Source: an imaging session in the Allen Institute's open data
# Inhibitory cells in visual cortex keep signalling change after a running mouse stops responding

This mouse ran about 1.4 km during an hour in which it could earn water by noticing that a picture had changed. For twenty minutes it caught nearly half the changes. In the last twenty it caught 2 of 115 and simply kept running. Yet the inhibitory neurons of its primary visual cortex marked each change almost as strongly at the end as at the start.

Other things moved these cells much more. Running lifted most of them by several times their response to a repeated picture. A blank screen split them by depth, raising many of the shallowest cells and lowering many beneath. And once, near the end, most of the population sank for a minute and a half while the mouse ran at full speed.

## The cells and the experiment

Inhibitory neurons control when and where cortical excitatory cells can fire. From other work, parvalbumin (PV) cells mainly inhibit cell bodies, somatostatin (SST) cells inhibit dendrites, and VIP cells mostly inhibit other inhibitory cells. Layer 1, just under the surface, has its own inhibitory cells among the feedback axons arriving from elsewhere in the brain.

Here all these classes carried the calcium indicator jGCaMP8s, so any class name attached to a group below is a guess. The recording followed 556 cell bodies in one adult male, head-fixed on a running wheel, in eight planes from 46 to 300 µm deep, about eleven times a second. That spans roughly layer 1 to the bottom of layer 2/3. "Shallow" means 46–124 µm and "deep" means 240–300 µm. Activity is given as the percentage change in fluorescence (ΔF/F). About a dozen cells were probably counted in two neighbouring planes.

One of eight photographs flashed for 0.25 s every 0.75 s, and a lick just after the photograph changed earned water. There were 335 changes, and 162 flashes were left out at random. Five minutes of grey screen came before and after the task, and a 30-second film shown ten times closed the session. By the protocol, this was a return visit to a second image set, so the pictures were probably recent acquaintances. The mouse ran for 82% of the task, typically at 50 cm/s.

## The change signal outlasts the behaviour

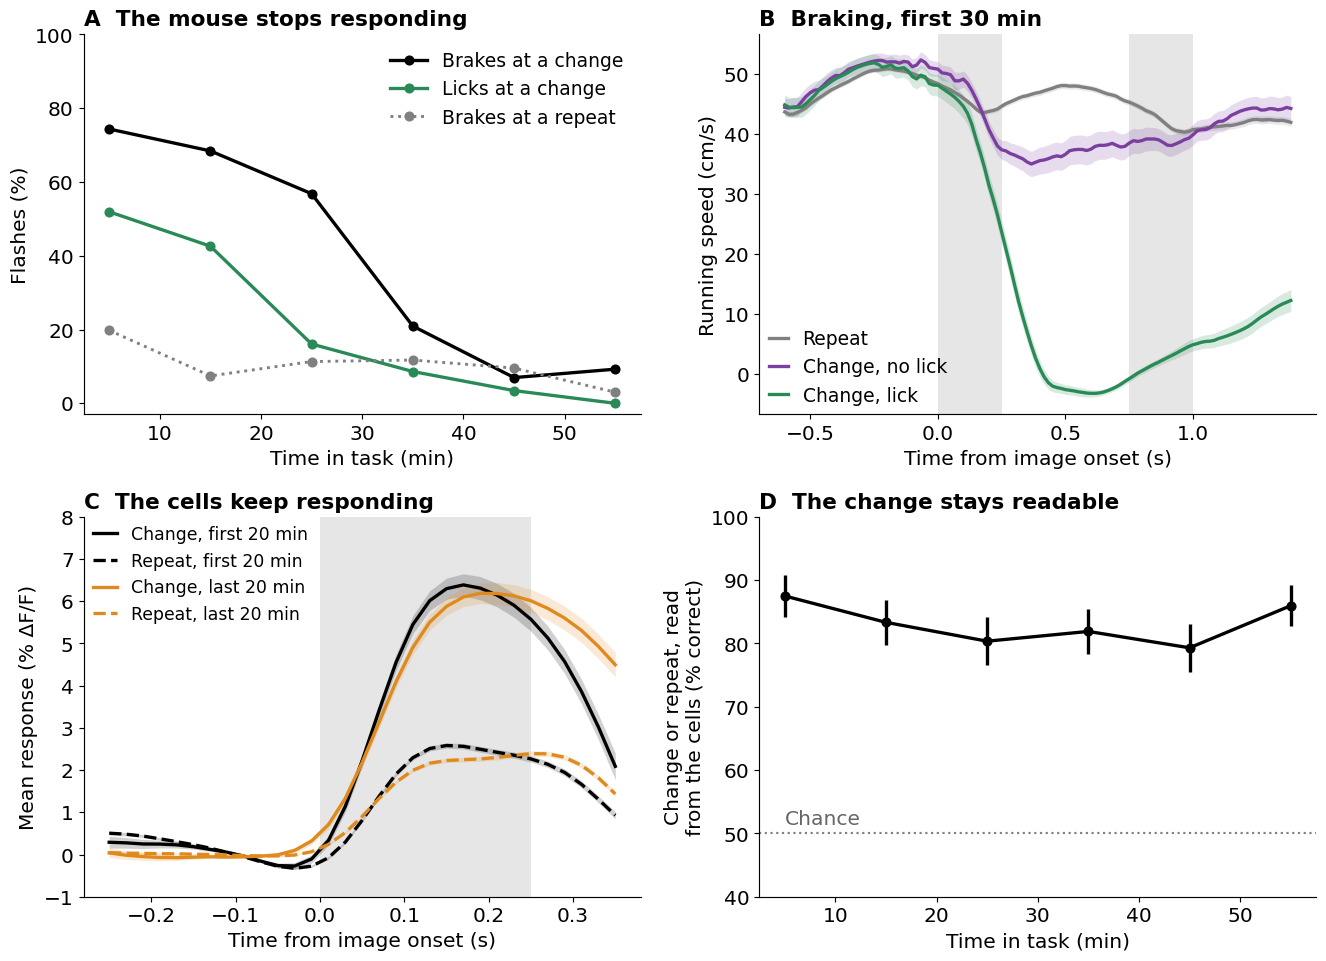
Grey bars in the figures mark images, and shading around a curve is its standard error.

The population answered a new picture about twice as strongly as a repeated one, and 78% of cells individually preferred the change. A single repeat was enough to remove the excess. Most cells also distinguished among the pictures: 57% of shallow cells and 92% of deep ones.

Behaviour collapsed over the hour (panel A). The mouse earned water on 46 of 101 changes in the first twenty minutes and on 2 of 115 in the last twenty. Its legs gave up too. Early on it braked, losing at least half its speed, at 71% of the changes it met while running. Late it braked at 8%, close to the 6% for repeats.

The cells carried on (panels C and D). With the mouse running, their mean response in the first 0.2 s of a change was 5.2% early and 4.9% late. The response to repeats was 2.2% and 1.9%. On held-out trials, that first 0.2 s of activity told a change from a repeat 85% of the time early and 83% late. The pattern also stayed the same, since a readout built from the early period alone scored 84% on the late one. The steady level beneath these responses did slide, from 19% to 12%, which could reflect waning engagement or drifting focus.

The likely mechanism of the change signal is adaptation. Synapses driven by the repeated picture weaken, and a new picture arrives through rested ones. Such a model accounts well for neural responses and errors in this task (Hu et al., 2021), and it needs no motivation to work. Whatever failed in this mouse probably lay downstream of these cells, although excitatory cells were not recorded.

## Before the lick comes a brake

The mouse's first visible answer came from its legs (panel B). Speed after a change departed from speed after a repeat at about 0.15 s, whereas the median rewarded lick came at 0.62 s. In the first half hour, all 45 timely licks to changes met while running came with a brake, and 13 more licks came just too late. The mouse also braked at 22 of 63 changes that drew no lick, 35% against 10% for repeats. Some apparent misses had therefore been seen. It also seemed to anticipate the rhythm, starting to slow about 0.2 s before each flash.

The inhibitory cells held only a faint forecast of the choice. Their mean response was no larger before a lick than before a miss, and 80% of unanswered changes still looked like changes in their activity. However, the pattern that distinguishes change from repeat was about half a standard deviation stronger before licks (p = 0.002, allowing for picture, speed and time in the session). A smaller, borderline difference was present in the first 0.15 s, before braking was under way.

Overall activity before a change did not predict a lick. The balance between the ramp and fall cells described next did so weakly (correlation 0.17, p = 0.01). That was one of several comparisons and is only a lead. The simplest reading is that these cells reflect the quality of the sensory evidence, while willingness to act is set elsewhere.

## A missing picture divides the cells by depth

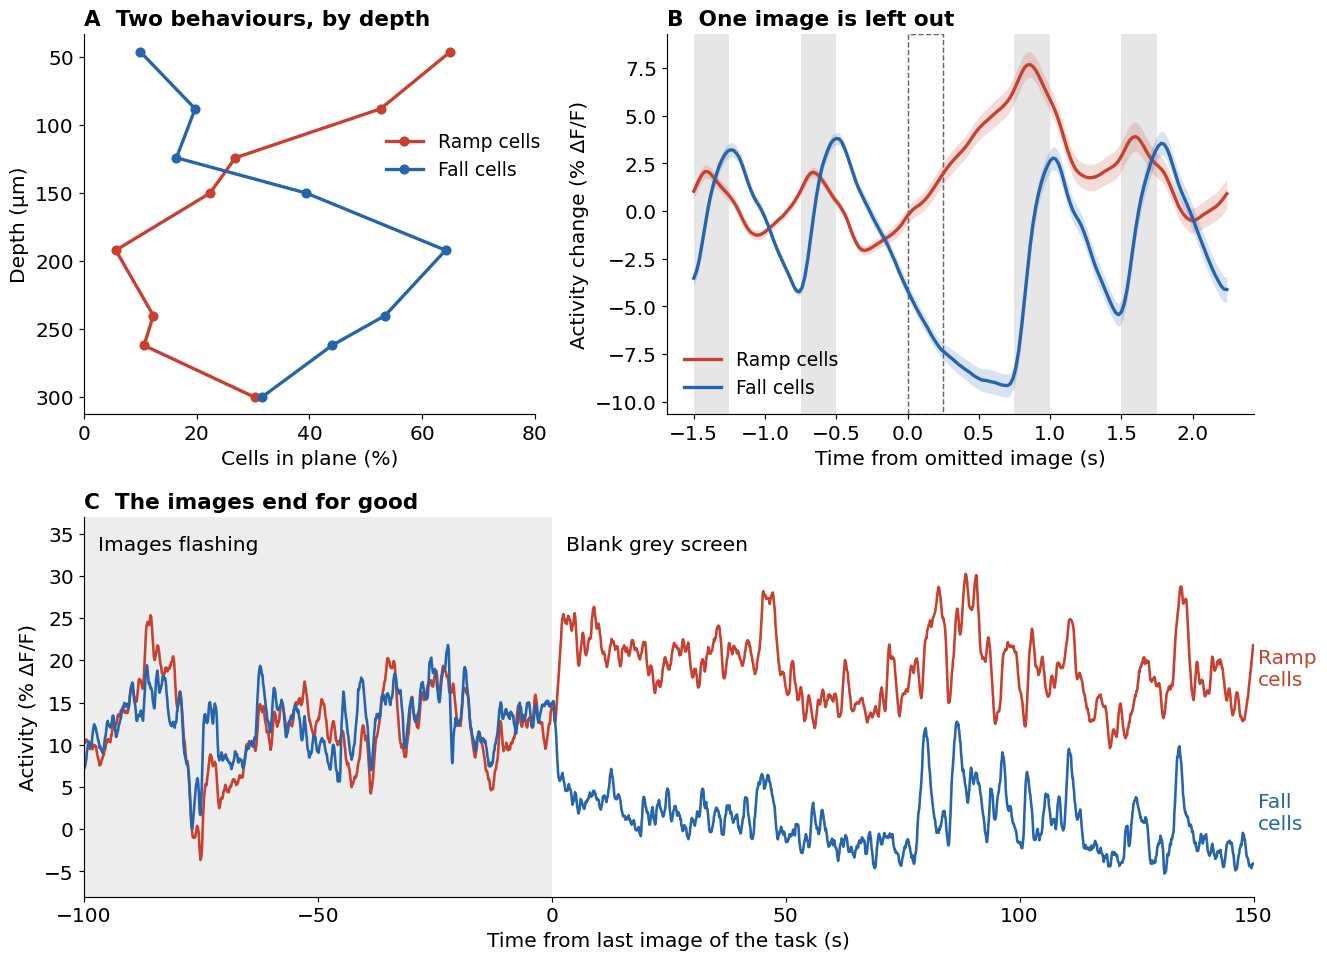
When a flash was left out, 157 cells (28%) climbed through the gap, ending a median 4.5% above their course on ordinary flashes. Call them ramp cells. Another 192 (35%), the fall cells, sank by a median 5.2% as their visual drive ran out. The remaining cells did neither reliably. Each cell's tendency was stable, correlating at 0.93 between alternate omissions. Panel B shows omissions that played no part in choosing the cells.

The two kinds were stacked (panel A). Ramp cells made up 65% of the cells at 46 µm and 53% at 88 µm, but only 6% at 192 µm. Fall cells ran the other way, from 10% at 46 µm to 64% at 192 µm. Unexpectedly, ramp cells became common again at 300 µm, where they were 30%. These did not line up with cells in the top plane, whose light could have leaked into that one.

The ramp belonged to the cells themselves, since the surrounding mesh of axons and dendrites, the neuropil, did not rise with them. It was also present at full size when the mouse kept running through the gap.

VIP cells are known to ramp during omissions of familiar pictures, and hardly at all with novel ones (Garrett et al., 2020). Some ramp cells are probably VIP cells, which would fit a circuit already treating the second image set as partly familiar. Yet ramping was commonest at 46 µm, within layer 1, where VIP cells are a minority. That suggests other layer 1 types ramp as well. Fall cells are plausibly PV and SST cells driven by the local excitatory response.

## The ramp looks like a return to the blank-screen level

A rise during a missing stimulus invites the reading that the cells are expecting it, or are surprised by its absence. Three observations here favour something plainer.

First, nothing happened at the moment the picture was due, which argues against surprise though not against expectation. The ramp began about 0.2 s after the previous picture went off. With the mouse running, it climbed at 9% per second just before the due time, 11% during it and 10% afterwards. Spiking in visual cortex shows the same unbroken climb (Nitzan and Buzsáki, 2025).

Second, the ramp did not fade with the mouse's interest. During running it measured 6.5% in the first half hour and 8.0% in the second. Meanwhile the mouse's own rhythmic slowing around each flash shrank from about 8 to 3.5 cm/s.

Third, when the pictures ended for good, three quarters of the ramp cells rose and stayed up (panel C). Over the next two minutes the group averaged 7% above its task level and fall cells 11% below, at nearly the same running speed. Ramp cells were still 4% up in the fifth minute. Across all cells, the response to one omission predicted the preference for a lasting grey screen (rank correlation 0.64). It did so equally well for the grey screen before the task, when no picture had yet appeared that day.

So ramp cells seem to be cells that are active when a running mouse faces a blank screen, and that each picture, after a brief excitation, pushes down. An omission gives them longer to recover. The push may come from fall cells. VIP and SST cells inhibit each other and prefer low and high contrast respectively (Millman et al., 2020), which could produce this alternation. Learning could still set the strength of the push, and one session cannot test that.

## Running raises the floor and brings out the ramp

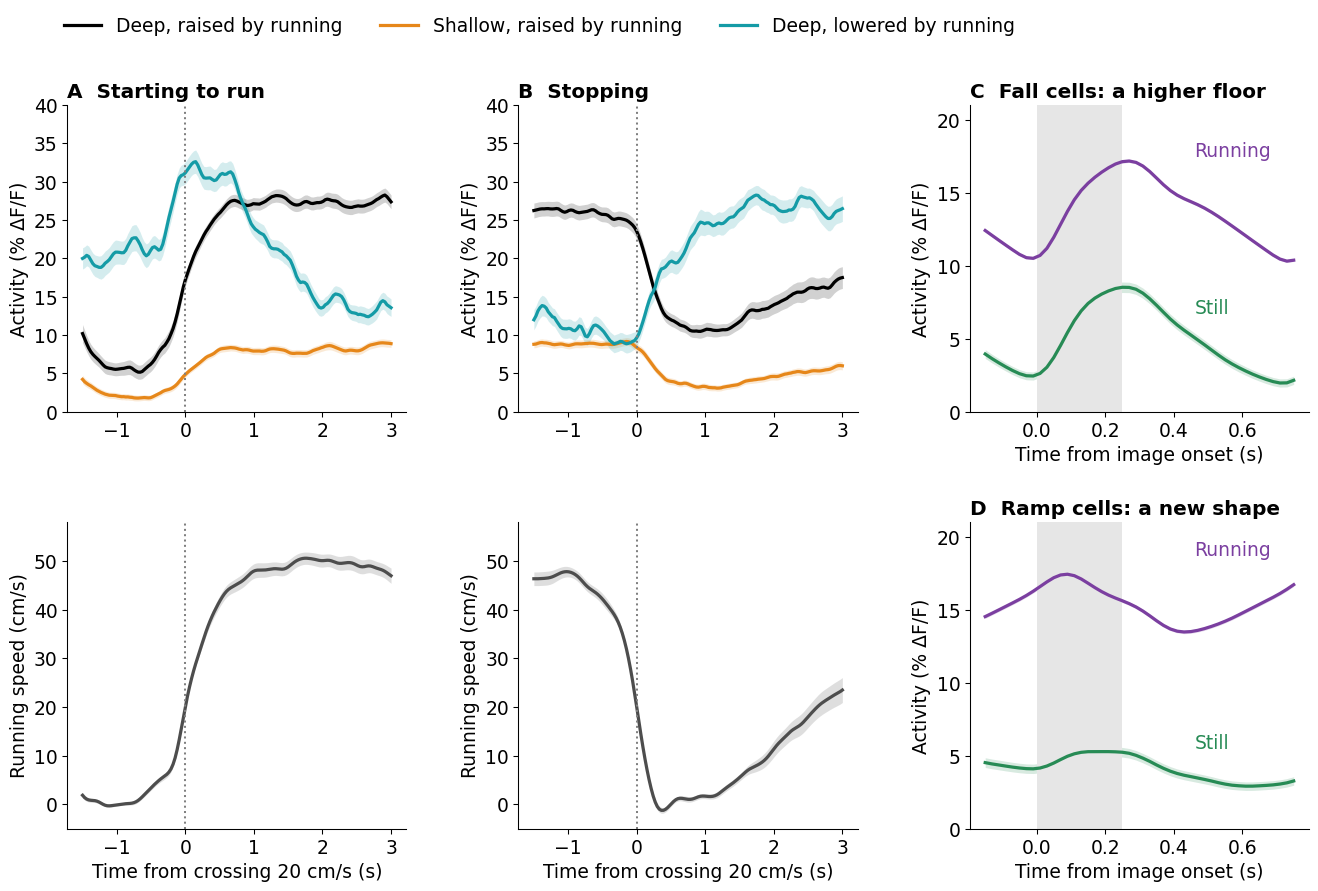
Running raised the activity of 476 cells (86%) and lowered that of 36 (6%), beyond what chance alignment with the running record would give. Averaged over all cells the lift was 11%, about four times the response to a repeated picture. It grew with speed up to roughly 40 cm/s and then levelled off.

From one flash cycle to the next, movement predicted 19% of the average cell's variation in held-out data, and the pictures 10%. Movement's share peaked at 33% at 240 µm and was only 12% in the top plane, although differences in signal quality contribute to that contrast.

Running is well known to amplify visual responses in cortex, but here the average picture response did not grow. It was 2.4% during running and 2.6% during standing, and even for each cell's best picture 3.3% against 3.2%. In fall cells the same response simply rode on a higher floor (panel C). Saturation of the indicator could hide some amplification, and the mouse's mostly brief pauses may never have let it relax.

That average hid two changes. Ramp cells took on a different rhythm (panel D). During running each picture pushed them down, and they climbed 2.5% before the next. During standing they gave a small bump and no climb. On the 20 omissions when the mouse was nearly still, their ramp was about 3%, against 7% during running. Running may thus supply the drive that each picture interrupts.

Cells also changed which pictures they favoured. Allowing for noise, their preferences correlated at only 0.4 between running and standing, against 0.7 between early and late running. A shift of gaze, which was not measured here, could do this.

The lift was prompt (panels A and B). Over 90 starts, the raised cells reached half their rise within a tenth of a second of the wheel doing so. Over 93 stops unrelated to a change, they followed the wheel down by about a quarter of a second, and gave no advance warning. A fast movement-related input, followed by the indicator's decay, would fit. Running is known to recruit PV, SST and VIP cells alike during visual stimulation (Pakan et al., 2016).

Part of the effect may be mechanical. The focus drifted 4–8 µm over the session, and cells that dimmed over the hour had larger running effects, as expected if running nudges the brain along the same axis. Movement of the brain is unlikely to explain it all, however. The neuropil brightened almost everywhere, and 77% of the 52 cells with stable brightness were still raised by running. Stable cells rose by only about 6%, so the size of the lift is less certain than its sign.

## A deep minority fires at the start of a run, then drops out

Of the 36 cells lowered by running, 27 were deep, and they made up 18% of the cells at 300 µm. They were more than a mirror image of the majority. As a run began, about three quarters of these deep cells first rose, and the group jumped by about 12%. Two to three seconds later it had sunk 6% below its standing level. After a stop it climbed about 15% over two seconds (panels A and B, teal).

These cells may receive the same fast excitation as their neighbours, followed by a slower suppression. Certain PV and SST subtypes are known to prefer rest, and subtypes that do so express more inhibitory acetylcholine receptors (Bugeon et al., 2022). Acetylcholine released during running is thus a candidate for the slow phase.

This is the least secure group in the session. Only 10 of the 36 dimmed with running before the brightening neuropil around them was subtracted. The climb after a stop was visible without that subtraction, but the dip below the standing level was not. Also, 30 of them grew brighter over the hour, so focus may contribute. A simple shift of focus would not easily give a rise followed by a fall, but the size of the suppression is uncertain.

## One slow fluctuation carries nearly all the cells

With pictures, running and licking accounted for, the cells still moved together. A single shared fluctuation held 18% of the remaining variance, against under 1% when cells were shifted in time relative to one another. It moved 94% of cells in the same direction and had a time scale of about five seconds. Its surges can be seen lifting ramp and fall cells together on the grey screen in the second figure.

It was about the same size at both depths, typically moving shallow cells by 3.8% and deep cells by 3.3%. Knowing this one signal, taken from cells in other planes, raised the predictable share of a shallow cell's activity from 21% to 38%, and of a deep cell's from 37% to 43%. Before neuropil was subtracted the two gains were similar, so the firmer difference is that deep cells followed the wheel more closely.

Groups within this common motion were loose. Leftover fluctuations correlated at 0.22 between ramp cells, 0.15 between fall cells and 0.12 between the two kinds. The last value is positive, so any mutual inhibition is outweighed by common drive. Sideways distance mattered little, with 0.16 for pairs within 75 µm and 0.13 beyond 250 µm.

A slow input reaching every depth suggests arousal, carried by neuromodulators or by feedback from other areas. Without a pupil measurement this remains a guess, and since the neuropil shared the fluctuation, blood flow or brain movement may contribute.

## Ninety seconds of fast running with the cells subdued

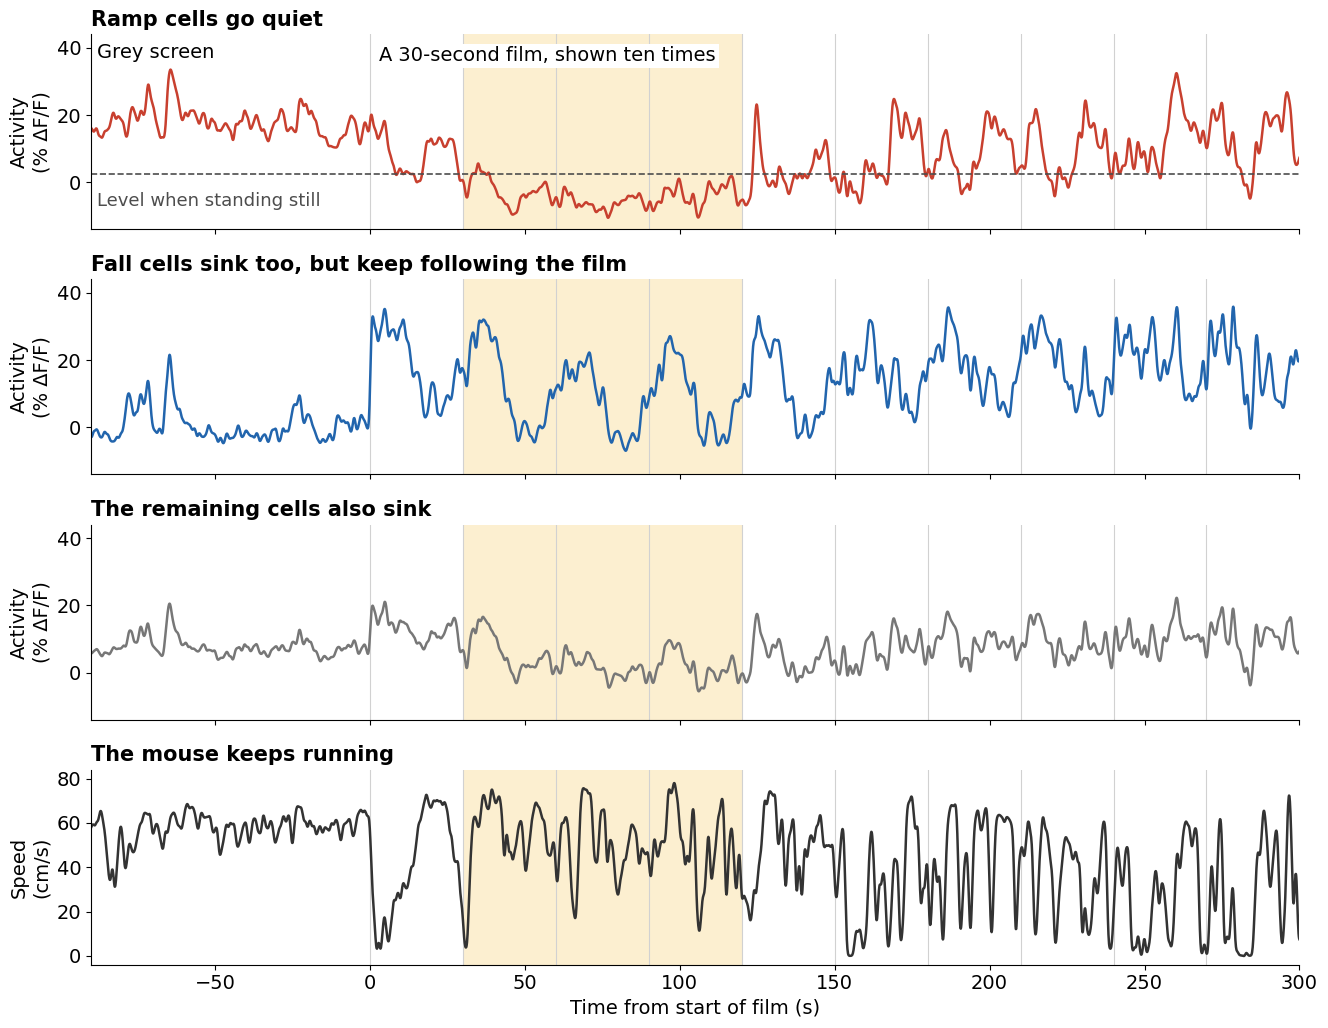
The closing film pulled running and inhibitory activity apart, most sharply in the ramp cells. Over the five minutes of grey screen beforehand, they sat at 19% while the mouse ran at 51 cm/s. During the second to fourth showings (yellow) the mouse again averaged 51 cm/s, but ramp cells sank to −4%. That is below the 2% they held when it stood still late in the task.

About two minutes into the film they began to recover. Over the last three showings they averaged 12%, although the mouse now ran in short bouts averaging 31 cm/s. Of the 157 ramp cells, 146 were lower in the quiet spell than both before and after it, and the dip was equally clear in uncorrected fluorescence.

The rest of the population sank with them. Fall cells averaged 10% in the quiet spell, against 19% in both the first showing and the last three. In all, 85% of cells were lower than in those last showings. Suppression by pictures can explain the ramp cells' initial drop but hardly the recovery, because the film was identical each time. Nor had the mouse stopped seeing or the recording failed, since fall cells followed the film with undiminished swings throughout.

Because both kinds sank and recovered together, a loss of common drive fits better than competition between them. The cells most tied to the slow shared fluctuation tended to dip furthest (rank correlation 0.49). One guess is that the arousal input lapsed while the legs kept going. This happened once, so the guess cannot be tested here. It does show that fast running is not sufficient to keep ramp cells active.

## What the session suggests

In this one mouse, inhibition in upper visual cortex combined three things. A brief response to pictures was doubled by change and nearly indifferent to whether the animal acted on it. A steady lift came with running, was tracked most closely by deeper cells, and brought out the ramp in the mostly shallow cells released by a blank screen. A slower state moved nearly all the cells together. The evidence is correlational, and the natural next question is whether the ramp and fall groups match molecular cell types.

